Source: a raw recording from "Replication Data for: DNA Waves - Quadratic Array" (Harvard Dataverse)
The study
Cell-free polymer physics. Solutions of purified, stained DNA are pushed by pressure through a microfluidic channel holding a square array of fixed micropillars (pitch about 18 µm). DNA length, concentration, buffer and pressure vary between recordings.

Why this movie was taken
It is one of many in the collection, and one of four with polarisation-split emission; it was not chosen for its content. Sample: phage lambda DNA (48.5 kbp), 400 ng/µL, 5x TE with beta-mercaptoethanol (inferred 3%), nominal pressure 1000 mbar; when pressure was switched on or off is unknown. Widefield fluorescence, 10x. Grey is DNA-bound dye (YOYO-1 per the paper), roughly following local DNA amount and illumination; pillars and walls are dark. Left and right halves are the same field in two emission polarisations (+45 and -45 degrees to the array's long axis; which is which is unknown); their difference reports DNA orientation. The channel lies diagonally; flow direction is not recorded. About 1.60 µm/pixel (inferred). 225 consecutive raw frames, 21.1 ms apart, 19 ms exposure, 27.62 to 32.34 s of a 60 s recording. Contrast is fixed, gamma 0.8, not comparable between movies. Single molecules are not resolved, and fluid can pass several pillars between frames.

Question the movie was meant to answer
How are DNA amount and orientation distributed across the array at this pressure, and do they change over time?

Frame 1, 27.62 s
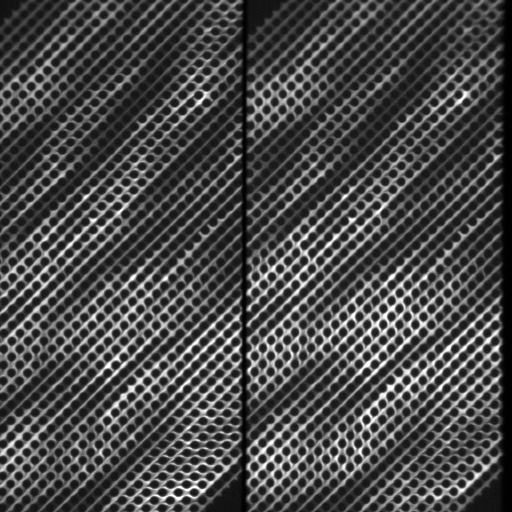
The system is cell-free: long, flexible lambda DNA driven by pressure through a square lattice of pillars. At 400 ng/µL the coils should overlap strongly. In solutions like this, chains passing between posts are stretched faster than they can relax, and the stored elastic tension can destabilise flow even when inertia is negligible. The recording asks whether that makes DNA amount and alignment uneven, and whether the pattern changes with time.

The solution is already far from uniform. DNA-rich bands and patches, many pillars long, alternate with depleted bands running roughly along the channel. In depleted bands, most of the signal lies in narrow, straight lanes between pillar rows, with little DNA in the gaps linking lanes. In rich patches, DNA fills those gaps and curves around the posts, its strands tilted to one side of the channel axis or the other.

Polarisation supports real differences in molecular orientation: the obliquely stranded domain near the lower corner of the array is stronger in the left half, whereas the oppositely tilted central and lower patches are stronger in the right. Neighbouring domains therefore probably hold stretched DNA deflected in opposite directions. Some patches have sharp edges, perhaps travelling fronts, but one frame shows neither motion nor flow direction.

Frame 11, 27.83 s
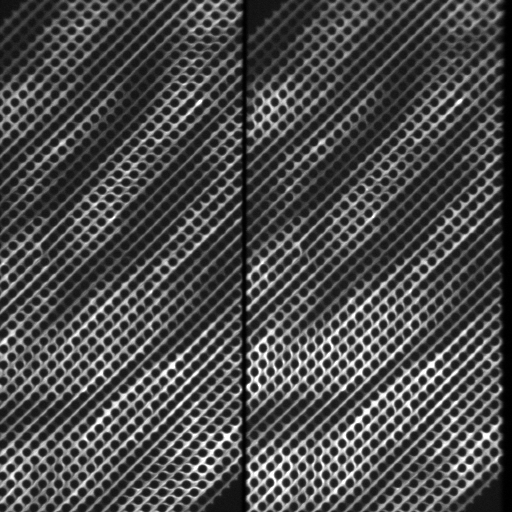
The DNA pattern is travelling, so the sharp patch edges seen earlier are moving fronts. Over 0.21 s most patches shift about two pillars toward the lower end of the diagonal channel, roughly ten pillars per second. The rich patch by the upper side wall shrinks from its trailing end, the central band's lower patch gives way to depleted lanes, and DNA fills the gaps of a formerly lane-like band above the central patch. Because these shifts build up gradually, the domains probably drift with the flow, although pattern speed need not equal fluid speed.

Orientation travels too. In the lower corner, the left-dominant oblique domain recedes and DNA bright in both halves follows it, consistent with differently deflected chains replacing it. The central patch stays stronger in the right half as it moves, so its molecular tilt survives many frames. Stretched chains probably share elastic stress across neighbouring lanes, keeping domains coherent. One compact bright spot barely moves, perhaps DNA held at a post.

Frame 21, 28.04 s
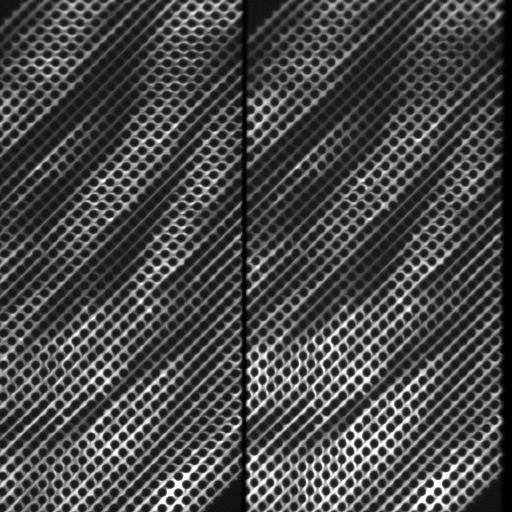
Oppositely tilted DNA domains are now organised in sequence along a travelling band. In mid-channel, a band that mainly held DNA in curved links around the posts becomes an obliquely stranded domain, stronger in the left half, while farther along the same band DNA remains tilted the other way and stronger in the right. Chains may therefore be deflected first to one side and then to the other, as expected if stretched DNA couples neighbouring lanes elastically, though the frames do not track fluid paths.

The left-dominant domain near the upper end also broadens, and DNA of the same tilt advances into the patch by the upper wall, displacing much of its right-dominant part. Between these bands, lanes dim and some links empty, so DNA stays sharply divided. The bright corner patch continues down-channel, but the large lower right-dominant patches shift less, so domains do not all travel at one speed. A compact spot persists at the central band's edge, still consistent with DNA held at a post.

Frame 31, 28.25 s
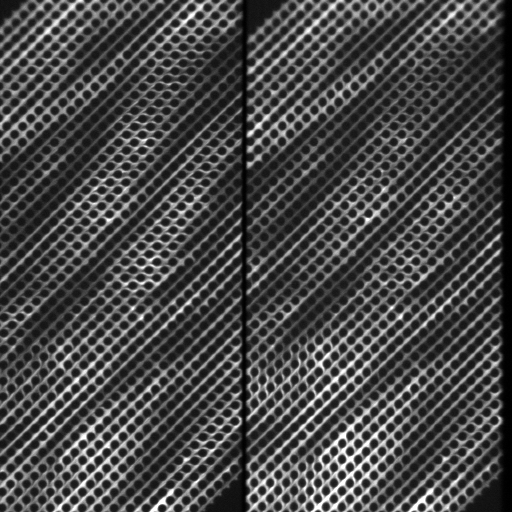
Stretched DNA is turning toward one tilt through the middle of the array. The central band loses about twice as much signal in the right half as in the left, while its lower neighbour gains in both halves but mainly in the left, so chain orientation changes more than DNA amount. Left-dominant tilt now covers about a quarter of the visible array. In the lower neighbour, this obliquely stranded domain also advances several pillars down-channel, while DNA of the opposite tilt persists mainly in the two large lower patches, which dim in places. Chains arriving with one deflection are probably replacing those with the other, although local reorientation could contribute.

By the upper side wall, many curved links give way to straight lanes, and the DNA-rich edge widens gradually into the neighbouring depleted band. That could be sideways spreading or a slanted domain edge carried past. The bright corner patch has mostly drained down-channel, leaving thinner, tilted strands behind it. The compact spot stays at the same post while the DNA around it changes, strengthening the case for DNA held there.

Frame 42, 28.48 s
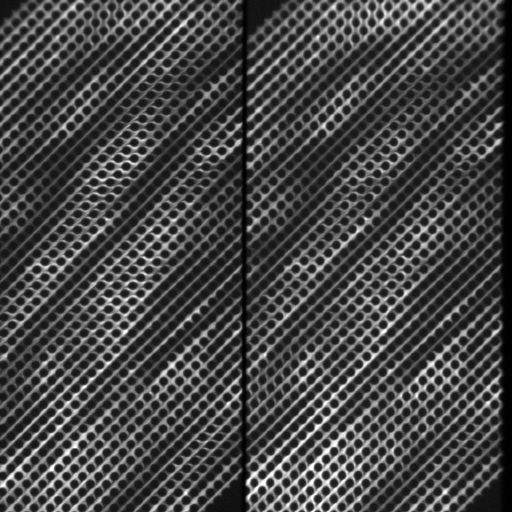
Tilted DNA domains keep replacing one another, and the left-dominant tilt does not take over the whole array. The central left-dominant band advances down-channel into the depleted wedge ahead of it. The right-dominant patch beyond that wedge shrinks and dims, while the large lower patch drifts several pillars down-channel. Near the upper field edge, a patch of steep strands, stronger in the right half, appears late in the interval, so oppositely deflected chains are probably entering from upstream.

Near the lower side wall, DNA gradually fills gaps in a depleted zone, forming a rich patch stronger in the right half. Mostly straight lanes lie upstream of it, so drift of an existing patch does not easily explain it. Lanes are probably giving up stretched DNA sideways, although unseen links may have been carried in. The adjacent left-dominant domain loses contrast. The compact spot stays put, consistent with DNA caught on a post.

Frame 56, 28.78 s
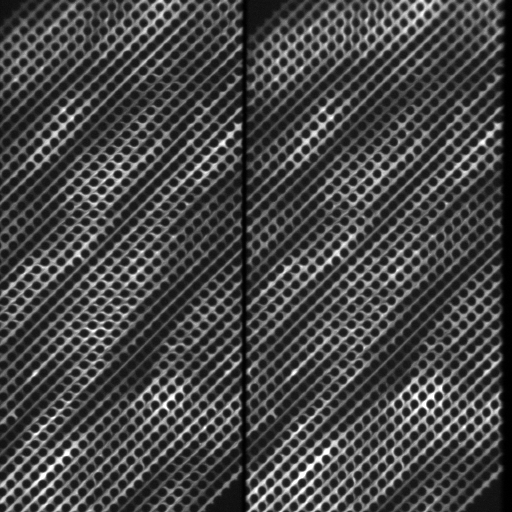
DNA is now concentrating as well as changing tilt. The rich patch that formed near the lower side wall drifts a few pillars down-channel and gradually becomes more compact. Its core brightens in both polarisations, pointing to more DNA locally rather than reorientation alone. Upstream, DNA fills gaps between formerly straight lanes, while the neighbouring wedge darkens and advances down-channel. Chains are probably being shifted sideways from some lanes into others, although arrival of already rich and depleted solution could look similar.

In the middle of the array, the left-dominant domain keeps advancing: slanted links spread down-channel, and the oppositely tilted strands ahead of them largely disappear. Along the upper wall the reverse happens, as DNA stronger in the right half fills gaps in former lanes. Opposite deflections therefore still coexist, with no sign of settling into one alignment. The compact spot is harder to distinguish beside a new bright streak just down-channel, so continued holding at its post is less certain.

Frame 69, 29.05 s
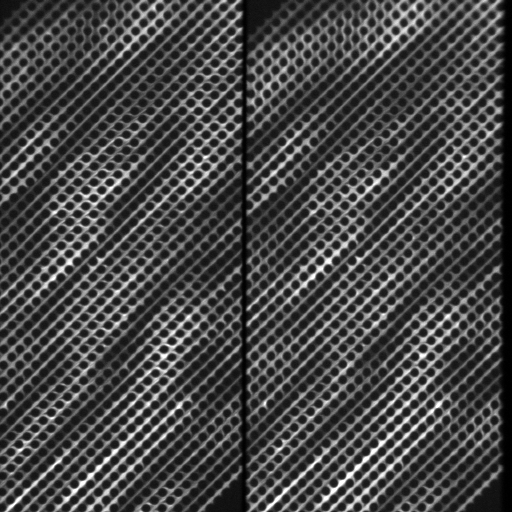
Stretched DNA is now feeding out of its concentrated patch into straight lanes. Near the lower side wall, the compact core stays prominent at first, then lengthens down-channel as its links thin and adjacent lanes brighten in both halves. Chains are probably following the channel again after their sideways excursion. Just upstream, former links empty into depleted lanes, leaving a sharp trailing edge.

Beside these lanes, DNA gathers along the edge of the depleted wedge into a new slanted domain. It brightens in both polarisations but more in the left, suggesting local enrichment plus a new tilt. Toward the upstream end of the array, left-dominant links likewise replace straight lanes, while the steep right-dominant strands persist by the upper wall. Lane and tilted states therefore seem to interconvert, though arriving solution could contribute.

The bright streak noted last time drifts several pillars down-channel, so it is not DNA held at one post. Another point, at the new trailing edge, stays put for about 0.1 s, perhaps a brief catch.

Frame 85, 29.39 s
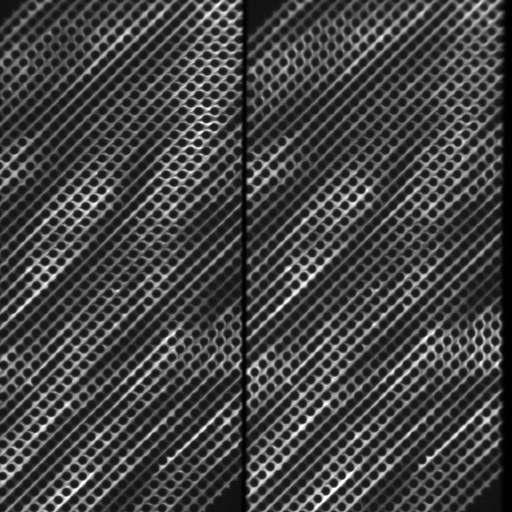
A new pair of strongly opposed DNA deflections has developed. Near the lower side wall, links around the posts become a compact domain of steep strands, far stronger in the right half. Upstream along the central band, flatter strands brighten and extend, far stronger in the left. Strand direction and polarisation agree, which strengthens the case that stretched chains lie along the visible strands.

The steep domain forms within about 0.15 s, faster than simple drift of the neighbouring patches would bring it in, so chains there are probably being turned locally. Its boundary with straight lanes then barely moves for the rest of the interval, though that is too short to show whether the domain is fixed in place. Down-channel, the slanted domain thins into lanes and the depleted wedge closes.

Late in the interval, a DNA-rich streak enters beside the lower wall, bright in both halves, and its tip runs about four pillars in 0.04 s, close to 2 mm/s. Chains in open lanes thus probably travel much faster than domain boundaries.

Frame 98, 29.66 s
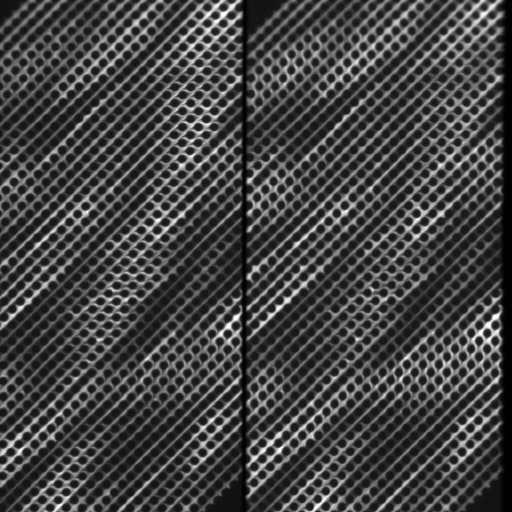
Opposed DNA deflections now lie side by side and both spread down-channel, with a depleted wedge opening between them. The central left-dominant domain extends several pillars, its strands veering toward the upper wall. The steep right-dominant domain near the lower wall also advances gradually into straight lanes, roughly doubling its area. If chains follow the strands down-channel, the two streams diverge, which could help explain the wedge, although already depleted solution may have drifted in.

Elsewhere, states exchange: the rich patch on the central band's upper side empties its links into straight lanes, while DNA fills gaps along the upper wall. The fast streak beside the lower wall slows to about a third of its speed, covering some six pillars in 0.2 s as its tip curls around posts, then fades; lane DNA apparently does not always outrun domains by much.

A compact spot stays at one post, bright in both halves, while domains pass, again consistent with caught DNA.

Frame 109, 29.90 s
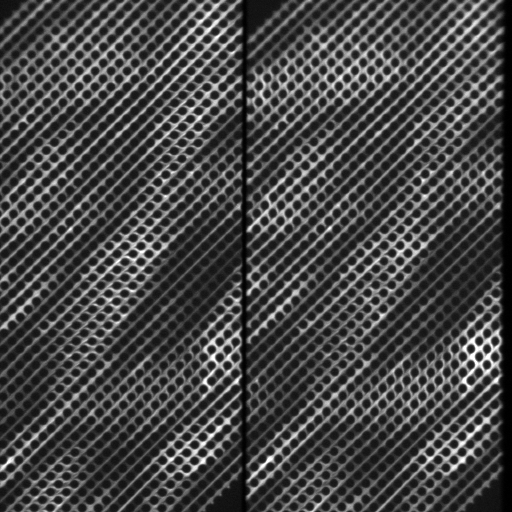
DNA is being sorted more sharply into rich patches and depleted lanes. Behind the steep right-dominant domain, a rich patch gradually drifts down-channel and brightens in both polarisations, so its core probably gains DNA rather than simply reorienting it. Its leading edge becomes abrupt across several lanes, as if arriving chains pile up where links slow their passage, though the frames cannot show chain speed. A second patch beside the lower wall likewise widens and fills its gaps.

Between the steep domain and the central left-dominant band, the depleted wedge darkens and widens upstream as faint links there empty. That fits the idea of diverging streams, but depleted solution drifting in could look the same.

Toward the upper wall, a single rich lane drifts down-channel while DNA fills gaps in neighbouring lanes, making a broader linked patch. The right-dominant links along that wall also spread into straight lanes. Sideways transfer of stretched chains could explain both, and the opposed tilts persist without settling into one alignment.

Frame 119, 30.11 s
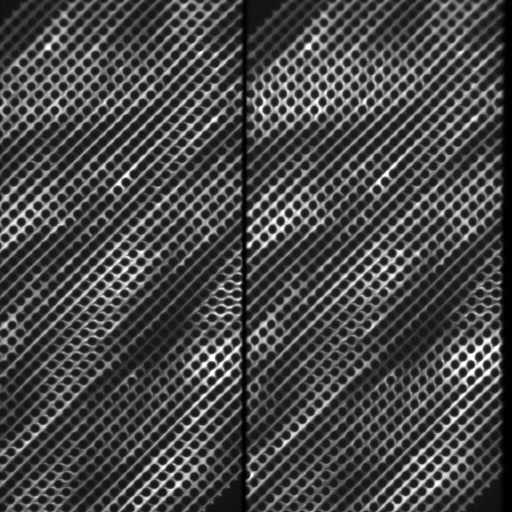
The deflected DNA states are being replaced from upstream. Behind the rich patch near the lower wall, a wedge of flat, wavy strands grows gradually, clearly stronger in the left half. Left-tilted chains therefore now follow the steep right-dominant domain, which persists down-channel, so this band again carries opposite deflections in sequence.

The rich patch itself creeps only a few pillars while its lower links give way to bright straight lanes; the abrupt front I read as a pile-up was thus short-lived. Beside the lower wall, a second patch stretches down-channel. The depleted wedge also drifts that way as linked DNA fills its upstream end, which favours transport of depleted solution, though diverging streams could still have created it.

In the upper-central lanes, left-dominant links clear and a rich streak enters late, its tip advancing about four pillars in 0.06 s and forking at a post. A straightened lane probably lets chains run fast until a link diverts them. Along the upper wall, right-dominant links brighten and spread sideways, so opposed tilts still coexist.

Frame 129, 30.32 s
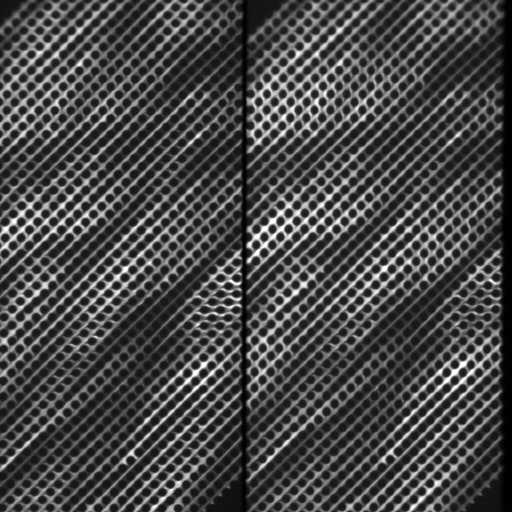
Lane-bound and linked DNA continue to interconvert in both directions. In the upper-central lanes, the rich streak slows after its tip forks, creeping about two pillars before fading. DNA fills gaps around it and joins the larger patch down-channel, consistent with links slowing chains and diverting them sideways, though incoming solution could contribute.

Near the lower wall the reverse happens: the rich patch gradually empties its links and lengthens into bright lanes. Late on, a streak from this bundle ends in a fork at a post well down-channel, so chains probably run along the cleared lanes until they spread again.

Behind it, the flat, left-dominant strands brighten and extend several pillars, while the steep right-dominant domain ahead fades to a remnant, so one deflection is again replacing the other. The depleted wedge narrows as linked DNA encroaches, yet upstream lanes below the upper-wall patch darken. Depletion is thus re-forming elsewhere, and the opposite tilt persists along that wall.

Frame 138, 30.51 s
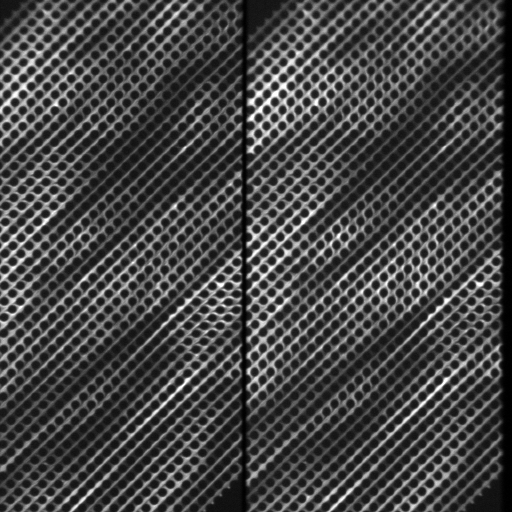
Depleted solution is expanding through the upper-central array while linked DNA sorts into opposed tilts. Lanes below the upper-wall patch keep darkening, and the gap lengthens down-channel. Beside it, the central rich patch gradually splits: flatter strands fill gaps on its upper side, while a compact cluster of steeper strands, stronger in the right half, forms on its lower side. The broad linked band below also turns right-dominant, dimming in the left half while brightening in the right, so its chains probably reorient or are replaced rather than simply increasing in amount. A right-dominant patch likewise appears upstream, perhaps carried in. Together these nearly double the right-dominant area, which now clearly exceeds the left-dominant one.

Near the lower wall, the forked streak creeps about five pillars, then gives way to straight lanes, so a fork only briefly holds chains back. The left-dominant flat strands spread but lose contrast, and late on a DNA-rich streak shoots from their upper edge along the depleted wedge, bright in both halves. Deflected chains there are probably being released into an open lane.

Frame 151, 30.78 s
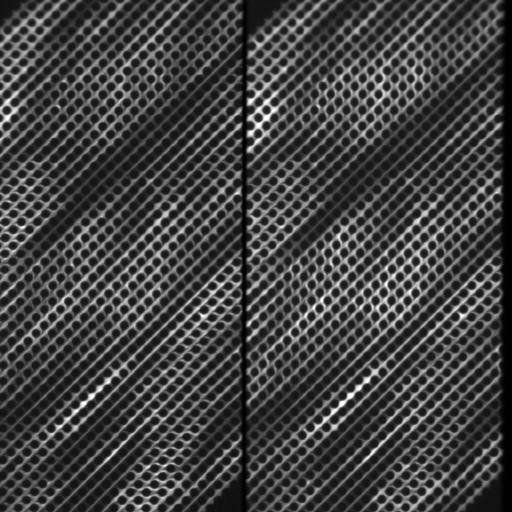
The right-dominant tilt is spreading to its widest extent so far, over a fifth of the visible array and more than twice the left-dominant area. The steep cluster extends into the linked band beside it, while the flat, left-dominant strands across the gap retreat down-channel; the dark wedge between them narrows to a point that advances several pillars. The two tilts could be steering chains apart around the wedge, but passive drift of depleted solution would look similar.

Near the upper wall, the rich patch drains down-channel, and steep links behind it brighten mainly in the right half, so newly arriving or reoriented chains take that tilt. One compact spot holds its post as the patch empties, as caught DNA would. Near the lower wall, linked DNA becomes flat and strongly left-dominant.

The released streak behaves differently from a simple free run. By 30.65 s a bright knot has formed in its lane; its rear then barely moves while a bright beaded segment extends about seven pillars ahead in both halves and begins filling neighbouring gaps. DNA is probably accumulating there where flow through the lane slows.

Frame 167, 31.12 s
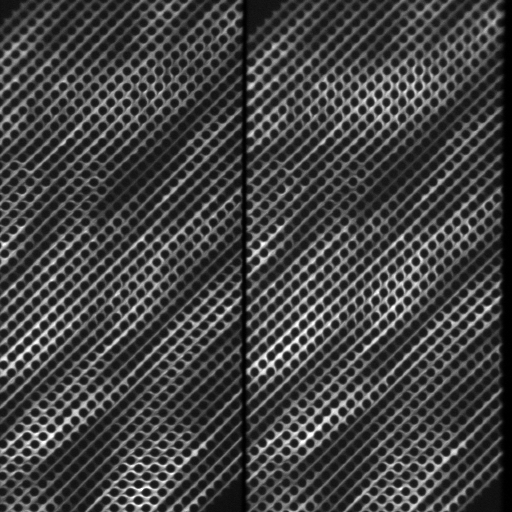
Concentrated DNA is being passed from one lane into its neighbours. The beaded segment drifts only a few pillars down-channel, and its bright lane peaks near 30.9 s and then gradually dims. Links fill on both sides until it becomes a patch several lanes wide, visible in both polarisations. In the first 0.1 s the lanes together still gain DNA, so supply from upstream helps build the patch. After that their total changes little while the source lane fades and adjacent lanes gain, so sideways transfer of chains is then more likely than arrival of an already linked patch.

In the central band the opposite conversion occurs. Toward its down-channel end, steep right-dominant links first brighten, then give way by about 31.05 s to bright straight lanes seen in both halves, so chains there probably realign with the channel. Upstream, the right-dominant tilt persists, as it does near the upper wall.

Faint, flat links appear inside the depleted wedge and close off its down-channel part, which simple divergence of two streams would not explain well. Near the lower wall, flat left-dominant strands brighten into a compact patch, and a DNA-rich streak appears late along its edge.

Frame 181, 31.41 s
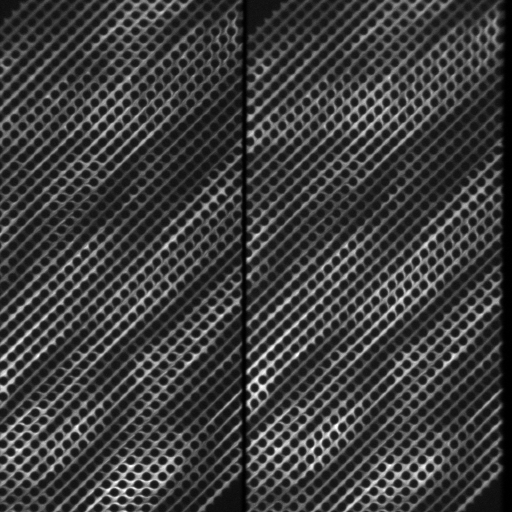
Concentrated DNA is fanning out in two directions as it spreads from its lane. The patch fed by the beaded segment splits gradually: flat strands on its upper side brighten in the left half, while a compact cluster of steeper strands, stronger in the right half, takes shape on its lower side from about 31.27 s. The central patch split the same way near 30.5 s, so this is probably a recurring route by which an enriched lane sheds stretched chains outward to both sides. If chains follow the strands down-channel, these paths diverge.

Near the lower wall, the streak creeps about two pillars, stalls and merges into the flat patch, consistent with links slowing lane DNA. Upstream beside the dark wedge, rich lanes drain and the depletion broadens. By the upper wall, many steep right-dominant links straighten into lanes bright in both halves, while similar links appear farther upstream. The tilt is therefore being lost and renewed at the same time.

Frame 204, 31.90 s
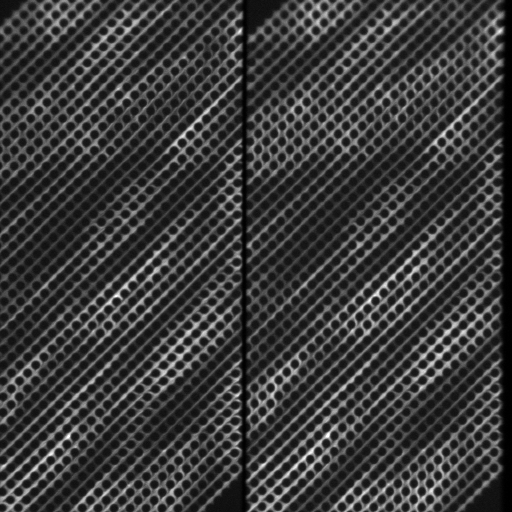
Rich lanes are again feeding stretched DNA into their neighbours, repeating the earlier bead-to-patch sequence. In the central band, steep right-dominant links first drain into lanes. From about 31.73 s one lane brightens into a knot, and links fill on its lower side into a patch bright in both halves. Down-channel, another enriched lane likewise becomes a linked patch with a sharp, slowly drifting rear, so the lane between them empties. Chains probably accumulate wherever links slow the flow.

The fan-out near the lower end proves temporary: its flat and steep branches both collapse toward straight lanes, the steep core lasting longest. Near the lower wall, the flat left-dominant patch moves down-channel and steep right-dominant strands replace it from behind, reversing the tilt there.

Depletion spreads down-channel through the middle as linked and lane DNA clears, reopening the wedge that flat links had closed. In the last 0.09 s a rich streak enters the upper-central lanes, running about eight pillars and already linking at its tip, consistent with another fast release.

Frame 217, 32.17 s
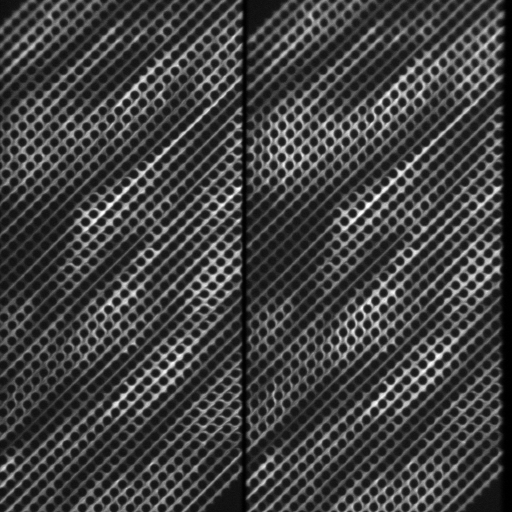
Fast lane DNA is again being slowed and turned into a linked patch. The streak's head slows briefly, jumps about four pillars in 0.04 s, then advances steadily at roughly 40 pillars per second, less than half its entry speed. It thickens in both halves and merges with the links ahead, so that together they form a sharp slanted front pushing into the depleted wedge. Chains probably feed the front from the still-bright lane behind it, losing speed as they spread sideways.

In the central band, the knot-fed patch does not keep its mixed signal: its links grow steep and become stronger in the right half, extending down-channel as its source lane thins. This recalls only the steep branch of the earlier fan-out, so splitting to both sides is not obligatory.

The upper-wall right-dominant domain also brightens, joined by an enriched band from upstream. Right-dominant tilt now covers about a fifth of the array and left-dominant tilt only a few per cent. Near the lower wall, flat left-dominant strands advance behind the steep domain, reversing that tilt once more. DNA amount and orientation thus remain unsteady.

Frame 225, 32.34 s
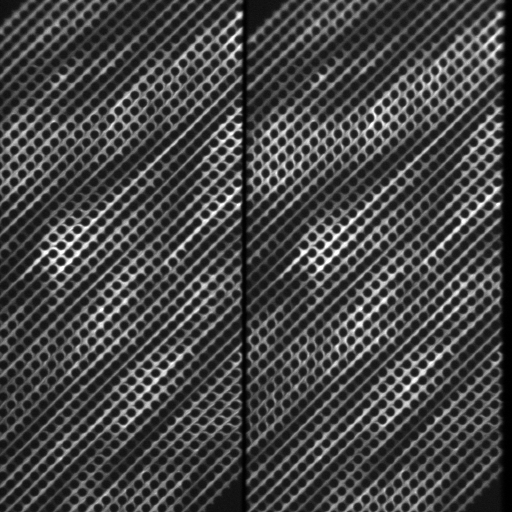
Lane DNA has now accumulated in a compact linked patch. The streak's front advances only about four pillars in 0.17 s, well below its entry speed, while links fill progressively over several lanes behind it and the source lane fades. The patch becomes more than twice as bright and does so in both polarisations, so local enrichment is more likely than reorientation alone. At its leading edge, narrow lanes reach into the depleted wedge, perhaps an early release, although the patch has not drained.

Upstream in the central band, a linked patch gives way to straight lanes. A streak there keeps its tip near the same posts for just under 0.1 s, then lengthens about four pillars within a frame, as if links held chains back until a lane opened. Another linked patch drifts in beside it. The knot-fed patch keeps its DNA but loses about half its right-half bias upstream, so its chains probably turn back toward the channel axis or are replaced.

The upper-wall domain loses some of its right-half bias down-channel. Across these 4.7 s, DNA amount and orientation keep changing through recurrent filling and emptying of lanes, probably driven by elastic stress, with no steady pattern reached.

